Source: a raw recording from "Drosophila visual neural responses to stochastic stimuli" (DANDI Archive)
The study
The authors change ion channel expression in single neuron types of the fly motion-detection circuit and ask how the timing of excitatory and inhibitory inputs sets the speed tuning of the direction-selective cells T4 (light edges) and T5 (dark edges).

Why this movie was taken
It is one recording of many, not chosen for what it shows. By its label it is a genetic control: CT1 driver (CT1 is an amacrine cell inhibiting T4), no manipulation. Living female Drosophila, optic lobe, two-photon imaging (930 nm) of T4 and T5 with GCaMP6f, brighter when calcium rises. Left: fluorescence, fixed contrast. Right: dF/F against each pixel's 25th percentile in the clip, black -87.2% to white +421.2%. The clip covers 0 to 59.69 s in 195 frames, each averaging 4 raw frames (about 0.31 s apart, taking 13 Hz as true; a series header says 3 Hz). It is only the first 780 of 12762 raw frames. The session included random gratings, but the stimulus during this clip is not stored. Stripes or uniform flicker are probably stray stimulus light; motion correction can leave jumps and black margins (71 raw frames were moved back). Smoothed 1 px, enlarged 2x; scale and orientation unknown.

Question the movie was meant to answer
Where and when, if at all, does calcium change in control T4 and T5 cells during the visual session?

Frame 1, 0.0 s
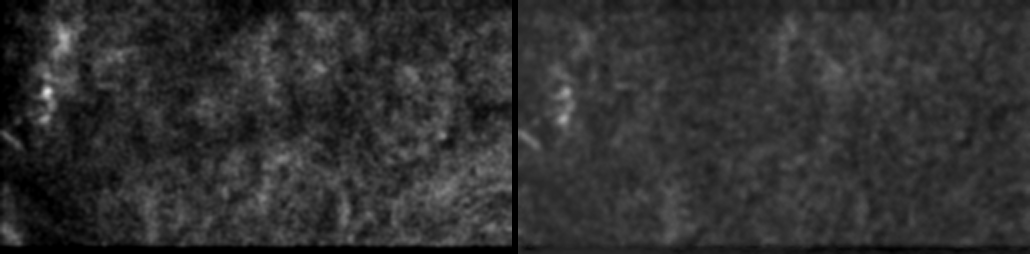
T4 and T5 neurons compute the direction of moving edges: T4 dendrites in the medulla read light edges, T5 dendrites in the lobula read dark ones, and both send axons to the lobula plate, where four layers each represent one preferred direction. From other work, a T4 dendrite combines excitation from cells such as Mi1 and Tm3 with inhibition from Mi4, C3 and the amacrine cell CT1, arriving at offset places and times. Motion one way lets excitation build before inhibition cuts it off, and that timing should set the preferred speed. Here CT1 carries only the driver, so its inhibition should be intact, and GCaMP6f in T4 and T5 shows what the normal circuit delivers as calcium.

At the start most of the neuropil is quiet: its diffuse, grainy fluorescence lies near baseline in dF/F, and the close-up shows no clearly active process. A small cluster of spots near one edge is the exception, bright in fluorescence and raised in dF/F, so it probably marks a few terminals or dendrites with elevated calcium. Fainter raised strips elsewhere could be weak activity, tissue movement or stray light. One frame cannot separate these, and neither the neuropil layer nor the stimulus is identified.

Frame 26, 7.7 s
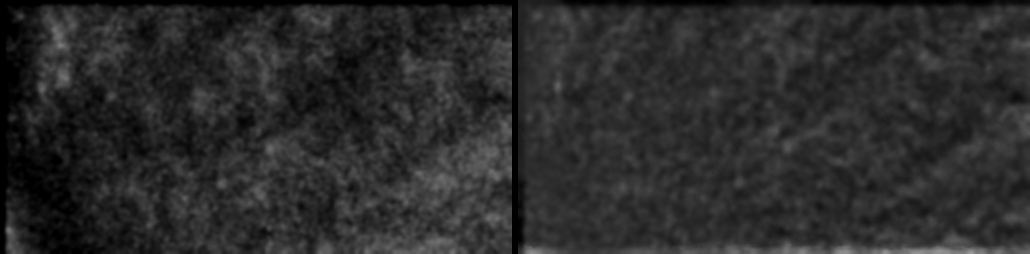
The few active processes at the edge of the neuropil have gone quiet, and no other group of T4 or T5 cells has taken over. Their dF/F is already near baseline by 0.3 s, when only a few weak processes elsewhere are raised; by 1.5 s these too have faded, and the neuropil stays quiet through 7.7 s. Dimmer fluorescence persists in the marginal strip, so the labelled tissue is still in view and its calcium has probably fallen. A drop within one frame fits the tail of a brief calcium rise, with pumps clearing calcium and GCaMP6f releasing it. However, the cluster and the short oblique process beside it vanished together, so a small change of focal plane could also have helped.

Faint oblique streaks in dF/F at 6.5 and 7.7 s follow the tissue's own texture, which has slipped slightly at those times, so they reflect displacement. In other work, T4 and T5 respond weakly without motion in their preferred direction, so this quiet could mean little effective drive, but the stimulus is unknown.

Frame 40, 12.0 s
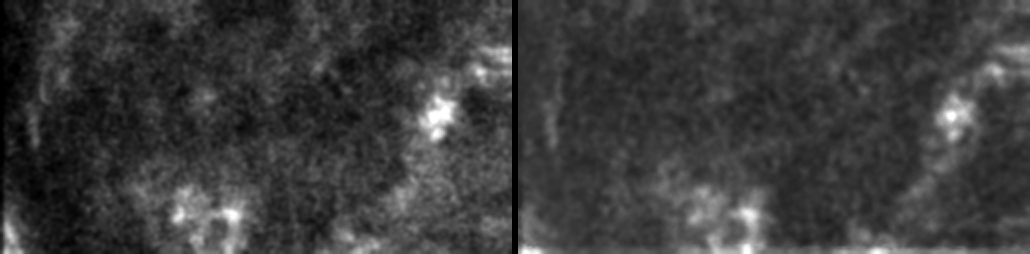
T4 and T5 cells have now become active in two patterns: a band that stays in one place, and a patch of drive that is starting to travel. A short oblique strip of processes rises at 9.2 s, strengthens to 10.2 s and dims by 11.1 s; by 11.7 and 12.0 s the strongest calcium is in a compact cluster slightly farther along the same band. A small central spot joins from about 10.2 to 11.1 s. Then, at 11.4 s, a group lights up on the far side near the lower edge. By 11.7 s the activity has moved inward along that edge, and by 12.0 s it is a ring-like group farther still, with the first processes almost dark again.

Dim background tissue keeps its place, so sliding cannot explain these rises. The three steps along the edge lie in order and follow each other at 0.3 s intervals, so they look like one advancing front rather than separate groups. Signal lasting about 3 s in the band probably needs sustained or repeated drive. The optic lobe keeps the eye's map of space (PMC5435463), so an edge moving over neighbouring visual points would recruit cells in such a sequence; without the stimulus, that is an inference.

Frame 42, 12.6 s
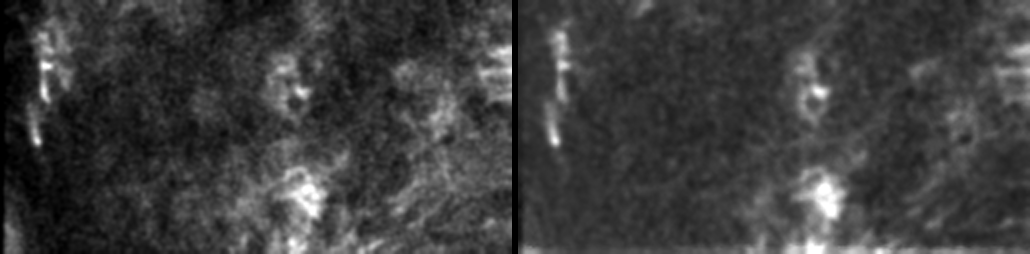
The front of drive keeps advancing along the lower edge, while processes at the neuropil's far margin are driven separately. The strongest signal near the edge moves steadily in the same direction at 12.0, 12.3 and 12.6 s, each position staying bright for only a frame or two, so each T4 or T5 group there is probably driven for well under a second. Meanwhile a chain of narrow processes at the far margin, faint at 12.0 s, brightens strongly in place by 12.3 s and holds at 12.6 s, so this is most likely a calcium rise. The compact cluster in the oblique band, active for much longer, fades over the same 0.6 s, a speed that GCaMP6f can follow if drive stops.

The chain stays put as the front moves, so whole-image displacement cannot explain the advance, and neighbouring cells probably take over in turn, as a passing edge could produce. A central group also appears, its processes ringing a dark, unlabelled or inactive profile. Fine oblique texture sharpens near the fading cluster, so a focal or local tissue shift may contribute there. Without the stimulus, motion tuning remains untested.

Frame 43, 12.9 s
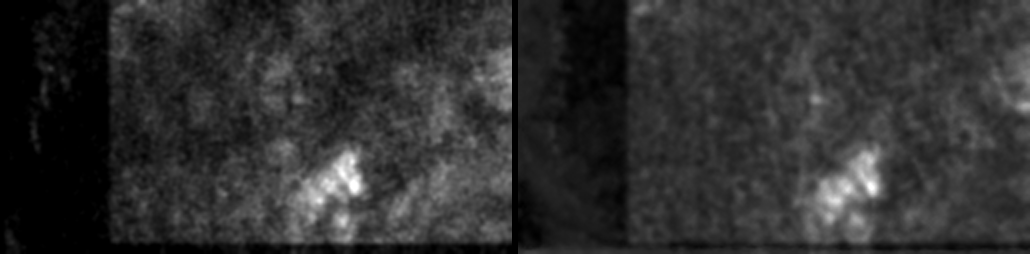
The front of drive near the lower edge has passed to T4 or T5 processes farther along, and it now turns onto the oblique band. At 12.6 s a faint arm reached out from the active cluster; by 12.9 s the strongest signal lies around that arm, while the earlier bright core is dimmer. Diffuse patches of labelled tissue elsewhere keep roughly their places, which favours a handover of drive between cells over displacement. The central group has dimmed to a weak spot, as expected if its drive stopped and GCaMP6f began releasing calcium.

The wide blank margin shows that the stored image had jumped and was moved back; whether the brain moved or the correction slipped cannot be told. Away from the activity, dim tissue lands back within a few pixels of its usual place, so the jump cannot have made the front advance, though a small focal change may blur fine processes. The far chain now lies in the blanked margin, so its loss says nothing about its calcium. A local sequence fits motion across neighbouring visual points, but that remains an inference.

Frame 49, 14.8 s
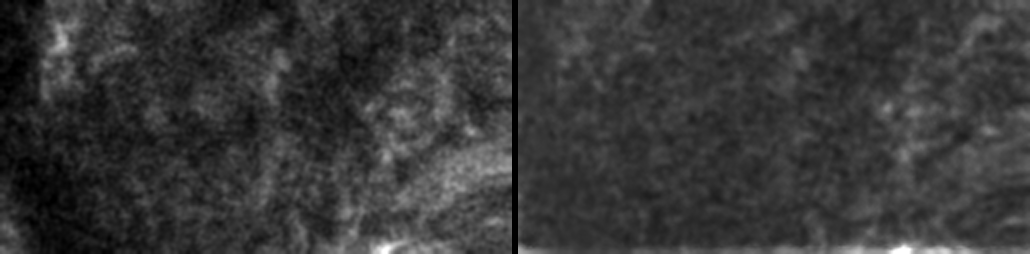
Active T4 or T5 processes continued the sequence along the oblique band, then lost most of their elevated calcium. By 13.2 s the signal has extended from the lower cluster to a small spot farther along; by 13.5 s that spot dominates as the first cluster dims, and at 13.8 s a curled process just beyond it is brightest. The spot stays nearly in place while fading from 13.5 to 14.5 s, which favours calcium and GCaMP6f decay over tissue sliding past, and supports the earlier idea of neighbouring cells driven in turn. Motion across the visual field could do this, but without the stimulus it is still a guess.

Fibre-like texture sharpens at 13.5 s, so a focal change probably sped the cluster's loss. By 14.8 s the tissue has shifted back and the far chain is visible again, with only weakly raised dF/F, so its activity has probably subsided. The bright lower rim is at a border often blanked by motion correction, where the baseline is unreliable.

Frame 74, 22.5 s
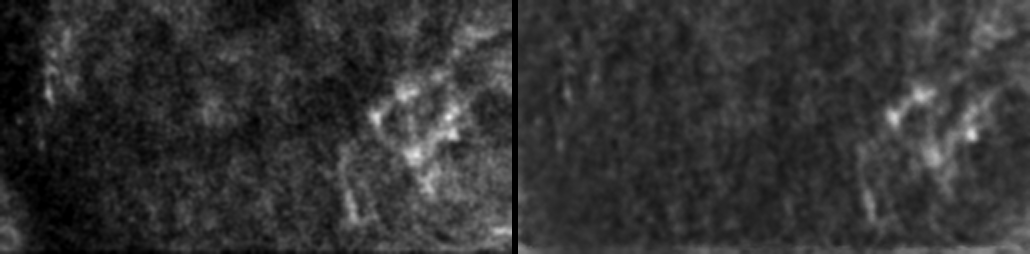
T4 or T5 processes at the far margin of the neuropil have been driven again and again, and neighbours there follow different time courses. The strongest burst comes first: at 15.1 to 15.4 s the marginal strip reaches the top of the dF/F range, while a separate cluster well inside the neuropil rises beside it. Both are much weaker at 15.7 s, but the strip is then partly or wholly blanked until about 16.9 s. At 17.2 s a tuft of processes and a rod-like process beside it are both high in calcium. By 18.2 s both have dimmed; at 18.5 s the rod alone is bright again, and by 20.0 s the tuft has recovered while the rod is low. Tissue movement would tend to affect both together, so these are probably different cells or branches with separate inputs, each receiving repeated drive.

By 21.2 s the far margin is nearly quiet and a diffuse central group is weakly raised. From 21.8 s calcium rises in beaded processes around a dark profile on the opposite side, reaching a high level by 22.5 s with a thin neurite nearby. This ring was faintly visible at 14.8 s, favouring a true rise, although the neighbouring fibre band has faded, so focus also probably changed. Direction tuning and CT1's contribution remain untested.

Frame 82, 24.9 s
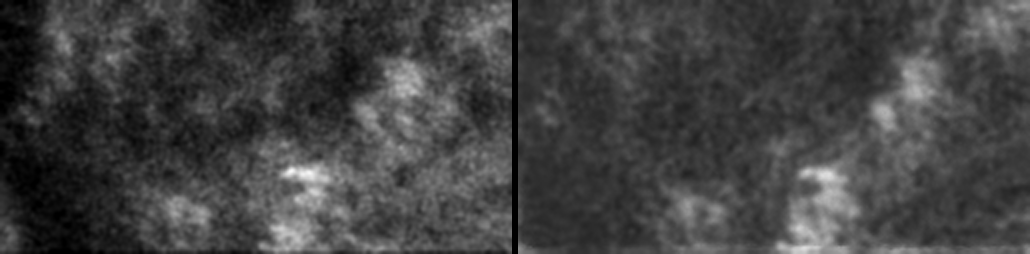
Drive is passing along a row of T4 or T5 processes near the lower edge, while the beaded ring holds its calcium through most of the handover. A rod-like process at the far side rises at 23.4 s and dims by 23.7 s, as a small cluster lights up farther along the edge. The activity strengthens slightly nearer the ring at 24.0 s, weakens there by 24.6 s as another group appears closer still, and that group dominates at 24.9 s. The ring stays nearly in place meanwhile, so sliding tissue cannot explain the sequence.

T4 and T5 keep the eye's map of space, so an edge crossing neighbouring visual points could recruit them this way; without the stimulus, that is a guess. The ring's roughly 2 s of elevated calcium suggests continued or repeated drive rather than one brief GCaMP6f transient. Its beads blur together at 24.9 s, probably because the brain moved, so the loss of its lower part is not clear evidence of falling calcium.

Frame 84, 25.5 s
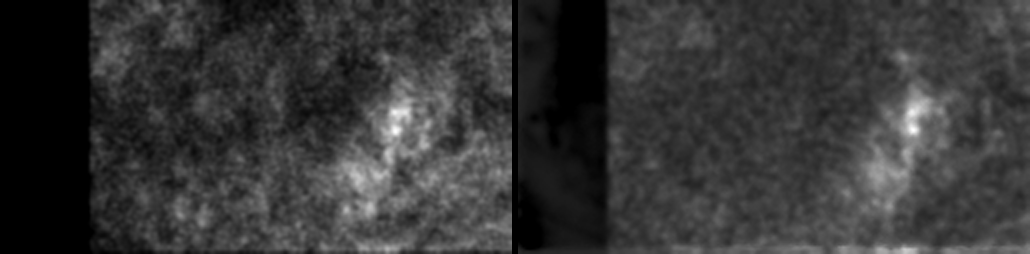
The wave of drive has carried on along the row of T4 or T5 processes and reached the ring. The group dominating at 24.9 s gives way by 25.2 s to a broader cluster nearer the ring; by 25.5 s that cluster has dimmed and the highest calcium is in a compact pair of spots on the ring's inner side. A faint spot was already there at 24.9 s and brightens nearly in place, while the small cluster farther back along the edge fades where it lies, so sliding tissue alone is a poor explanation. The whole crossing, from 23.7 to 25.5 s, follows the same route in the same direction as the front of 11.4 to 13.5 s, about 12 s earlier, and takes about as long. A repeated route and speed are what neighbouring cells would show if a similar moving stimulus crossed their receptive fields again.

The first group loses most of its signal in about 0.3 s, fast for GCaMP6f, and the ring's upper beads fade over the same step. The stored image also jumped, opening a wide blank margin, but dim tissue away from the activity keeps its place and texture, so refocusing can explain only part of these losses.

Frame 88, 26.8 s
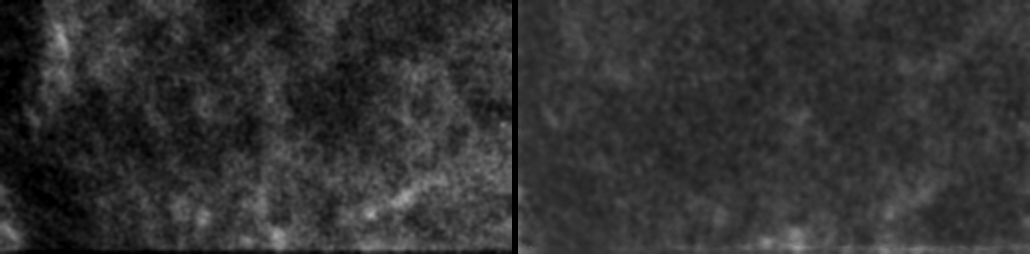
The wave of drive along the row of T4 or T5 processes has ended at the ring, and no neighbouring group beyond it has taken over. The compact pair of spots on the ring's inner side loses much of its signal by 25.8 s and is near baseline in dF/F by 26.2 s. The broader cluster behind it fades at least as fast. A fall over roughly 0.6 s fits drive stopping, with calcium being cleared and GCaMP6f releasing it. The image also shifted back as the blank margin closed, so refocusing probably sped the first step. Staying low through 26.8 s suggests that drive really ceased, perhaps because an edge left these receptive fields, but without the stimulus that is a guess.

By 26.8 s an oblique strip of processes stands out near the lower edge, yet its dF/F is only weakly raised, so it is either slight new activity or fibres returning to focus. The far-side process is bright but near baseline in dF/F, so its brightness probably reflects resting indicator rather than a calcium rise.

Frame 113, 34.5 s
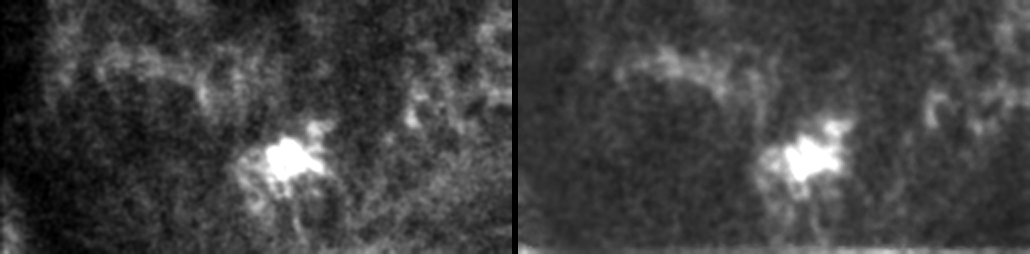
After about six seconds with almost no drive, a strong wave of calcium has entered the neuropil and swept to its centre. The neuropil stays near baseline from 28.0 to 32.9 s, apart from small spots at the near edge around 30 s. At 33.5 s a chain of bead-like T4 or T5 processes suddenly reaches the top of the dF/F range, on the flank of the neuropil where the two earlier waves died out. By 33.8 s the activity has spread down an oblique band leading away from it, by 34.2 s a compact group at the band's inner end is brightest, and by 34.5 s the central core beyond saturates over a larger area than at any time before, so its true peak may be higher.

Each step begins where the last one ended, at about 0.3 s intervals, so neighbouring cells are again recruited in turn, but starting from the opposite end of the earlier route. Thin processes leaving the core also brighten, as expected if calcium rises in connected branches. An arched band and a beaded group elsewhere are moderately raised at the same time, so separate cells share in the drive. A stimulus moving the other way could produce this, but that is an inference.

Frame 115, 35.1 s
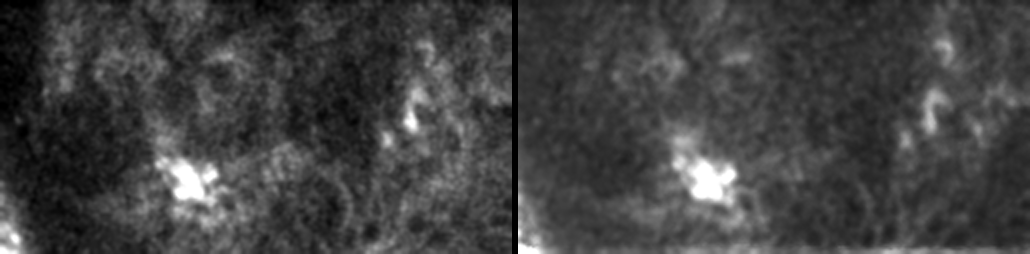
The wave of drive has moved on from the central group of T4 or T5 processes to neighbours on the side away from the beaded group. At 34.8 s the central core has fallen from the top of the dF/F range to a patchier, moderate level while a separate spot and a thin branch rise beside it. By 35.1 s a compact cluster next to that spot reaches the top of the range, and the old core is only faintly raised. The beaded group holds its place and brightens slightly, so whole-tissue sliding cannot explain the shift. The direction continues that of 33.5 to 34.5 s, so cells at the front are probably gaining excitation as those behind lose it.

An edge crossing neighbouring receptive fields could recruit cells this way, but that is an inference. The core's near-complete loss in 0.6 s is fast for GCaMP6f, and dark profiles and fibres look sharper nearby, so a focal shift may have helped. The arched band splits and dims, which fits fading drive.

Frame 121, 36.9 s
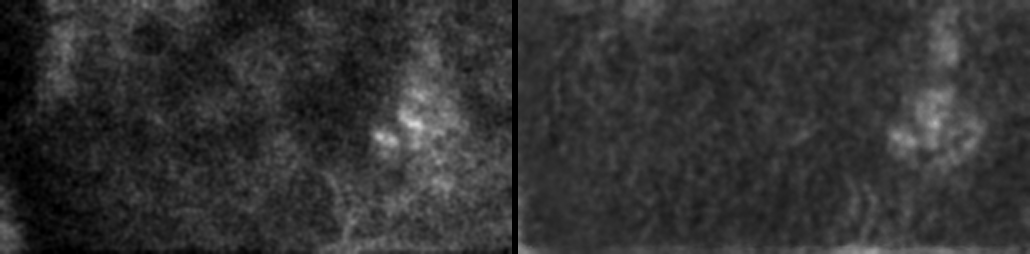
The wave of drive has crossed to the far margin and died out, while the beaded group behind it stays active. By 35.4 s the cluster has dropped from the top of the dF/F range to scattered spots, and T4 or T5 processes beyond it, farther from the beaded group, form a broad raised arc. That arc is weaker and shifted outward at 35.7 s, touching the marginal strip, and the region is near baseline by 36.0 s. The whole crossing from 33.5 to 35.7 s runs along the route of the waves at 11.4 to 13.5 s and 23.7 to 25.5 s, but in the opposite direction and at a similar pace. A stimulus moving the opposite way across the same visual points would do this, and T4 and T5 subtypes preferring opposite directions exist in every column (PMC7069908); which subtypes fire here is not visible.

The beaded group holds its calcium in place, is brightest at 35.7 s, then gains a neighbouring spot at 36.6 s and a broader ring of processes by 36.9 s. Its signal of over 2 s suggests sustained or repeated drive, recruiting neighbours late, although blurred beads at 36.9 s mean that movement may exaggerate the spread.

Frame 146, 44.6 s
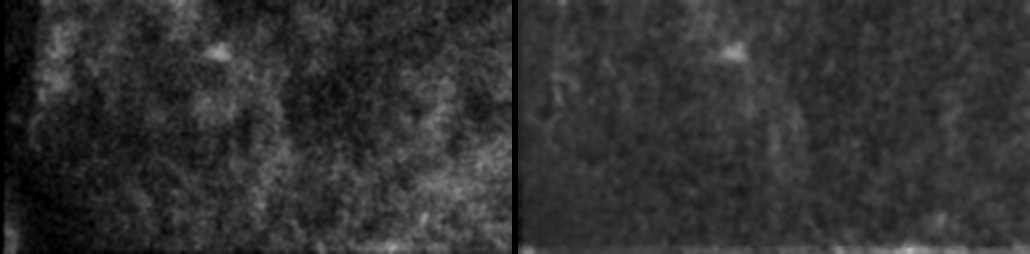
Between the sweeping waves, two separate populations of T4 or T5 processes flicker in place on different schedules. The beaded group is strong at 37.5 s, near baseline by about 39.4 s, and peaks again as a more compact core at 41.2 and 42.8 s before fading by 43.7 s. Its dim tissue stays in place during the gaps, so drive probably stopped and returned, supporting repeated rather than continuous input.

Meanwhile, a central cluster toward the lower edge rises with the beaded group at 37.5 s but peaks at 39.4 and 40.3 s, when that group is low, then dims nearly in place over the next few seconds. Weaker patches farther from that edge are raised between 42 and 44 s, and a small spot near the opposite edge brightens at 44.6 s. That spot was already faintly raised at 38.8 to 39.1 s, alongside the cluster, so a slow advance from one to the other is not supported; they are more likely separate processes with their own inputs. Staying in place for seconds, this activity differs from the fast crossings and may reflect another kind of stimulus. Fibre texture changes by 44.6 s, so refocusing may have hastened the final loss.

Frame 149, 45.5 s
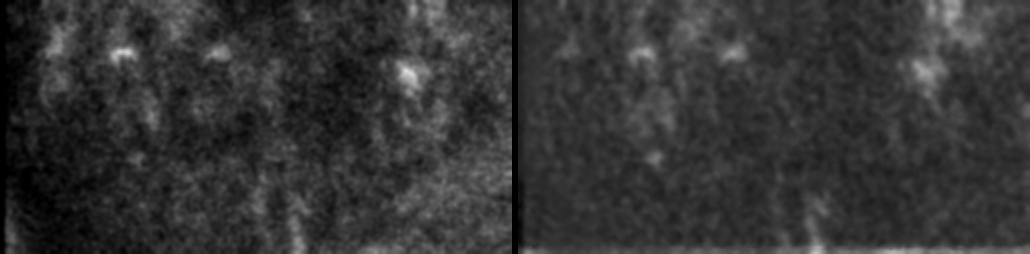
Several separated groups of T4 or T5 processes have been driven almost together, ending the brief lull. The small spot near the neuropil's edge peaks at 44.9 s, then dims in place by 45.2 s, as a narrow process at the lower edge rises. By 45.5 s a compact cluster and diffuse neighbours are raised on one side of the spot, and an arched process with fainter processes and a small spot beneath it on the other. The cluster's region was near baseline at 45.2 s, so its calcium rose within about 0.3 s, a rise GCaMP6f can follow.

The original spot and narrow process change little during that step, so a whole-field focal shift is a poor explanation, though local refocusing remains possible. The compact cluster lies on the flank where the wave of 33.5 s began, 12 s earlier, so it may be the start of another crossing rather than part of a single simultaneous event. The other groups could be cells viewing other points of the same scene, but without the stimulus that is a guess, and coincidence is possible.

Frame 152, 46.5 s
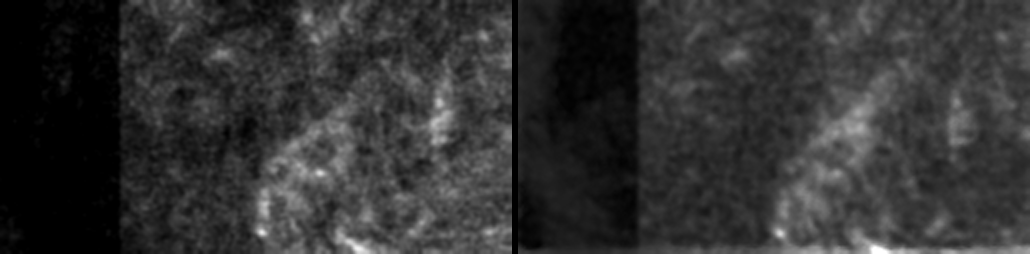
A broad wave of drive has swept through T4 or T5 processes toward the lower edge, starting from the compact cluster. At 45.8 s calcium rises strongly in bright spots around the cluster and more weakly in processes beyond it that surround dark profiles. By 46.2 s the first spots have dimmed and those farther processes are strongest. By 46.5 s the front lies closer still to the edge, as a weaker oblique band trailing back toward the start. The wave retraces the route of 33.5 to 34.5 s in the same direction, 12 s later, so cells along it have been driven twice in the same order.

The small spot elsewhere and a process beside the wave stay nearly in place, so whole-image sliding cannot explain the advance. An edge crossing neighbouring receptive fields could, and repetition makes a recurring visual stimulus more likely than chance, though it cannot be seen. The stored image jumped and was moved back, and sharper fibres at 46.5 s suggest that some refocusing exaggerated the fast losses. The arched process now lies in the blanked margin, so its calcium is unknown.

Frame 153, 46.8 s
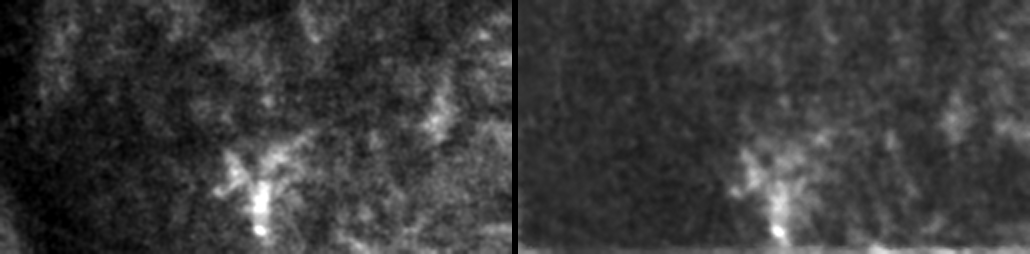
The wave of drive has moved on to T4 or T5 processes at its leading end, where calcium is now concentrated. A rod-like process near the lower edge, moderately raised at 46.5 s, brightens strongly almost in place by 46.8 s, and a forked process just ahead of it newly rises. Behind them the oblique band has shortened, its far part is close to baseline and the small bright spot inside it is gone. This handover continues the earlier direction, so cells at the front are probably gaining excitation as those behind lose it. An edge crossing neighbouring receptive fields could do this, but that remains an inference.

The separate process beside the wave keeps its position, which argues against simple sliding. The wide margin has closed, and a small change of focus may have sharpened the rod and hastened the losses. The uncovered area, where the arched process had been, is near baseline in dF/F, so its activity has probably subsided.

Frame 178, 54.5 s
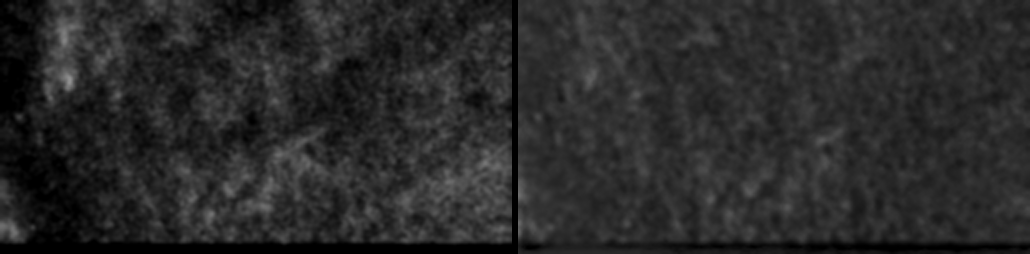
The wave of drive has run on across the neuropil to its far margin, and T4 and T5 calcium has then settled near baseline for the last few seconds. At 47.1 s a broad, patchy group just beyond the fork is strongest; by 47.4 s it lies farther on, by 47.7 s the front is an oblique row of bright spots close to the margin, and at 48.0 s the marginal strip itself is active and the row fading. So the strip's burst looks like the last step of the crossing, which took about 2.5 s and followed the route and direction of 33.5 to 35.7 s. A separate process on the edge opposite the lower one is also driven from 47.1 to 48.0 s, and a weak ring lingers on the wave's path at 48.0 to 48.3 s.

By 49.2 s the strip has dimmed while a short process just inward is high, as are a spot near the lower edge and, weakly, a diffuse oblique band on the opposite side. Only a faint curved band and a weak group beside it remain at 50.5 to 51.1 s, and dF/F stays low through 54.5 s. The marginal strip is still visible in fluorescence, so labelled tissue remains in view there and drive has really dropped. Quiet fits little preferred-direction motion, but the stimulus is unknown.

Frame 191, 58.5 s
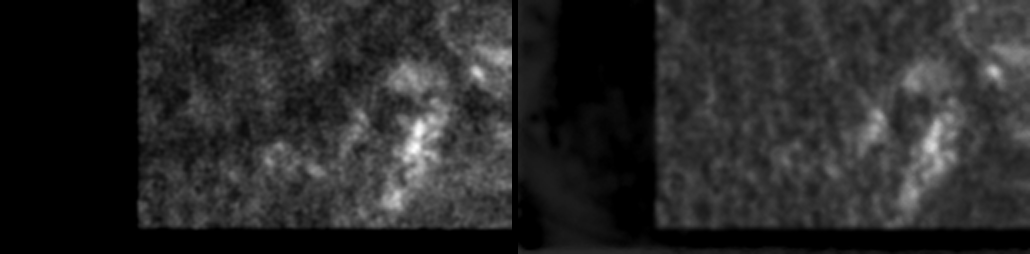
After roughly three more seconds of quiet, a local group of T4 or T5 processes on the side away from the marginal strip has been driven again and its activity has spread. The region is near baseline at 57.2 s; a small spot appears at 57.5 s, by 57.8 s calcium is high in a compact core with weaker processes around a dark profile, and by 58.2 s the core is much brighter. This is the place where activity first rose at 9.2 s, about 48 s earlier, and the same oblique shape is forming. The marginal strip and dim tissue keep their places, so this onset is probably a true calcium rise.

By 58.5 s the core stays bright and has extended into an oblique strip, while the diffuse patch across the dark profile strengthens and a separate spot appears beyond it. Unlike the travelling waves, the first processes remain active as others join, as they did at 9.2 to 10.5 s, so drive probably continues. A return of the same visual pattern would explain it, though the stimulus is not recorded here. The stored image has jumped, blanking a wide margin, and background dF/F is slightly raised, so a focal change may exaggerate the spread. The marginal strip's calcium is now unknown.

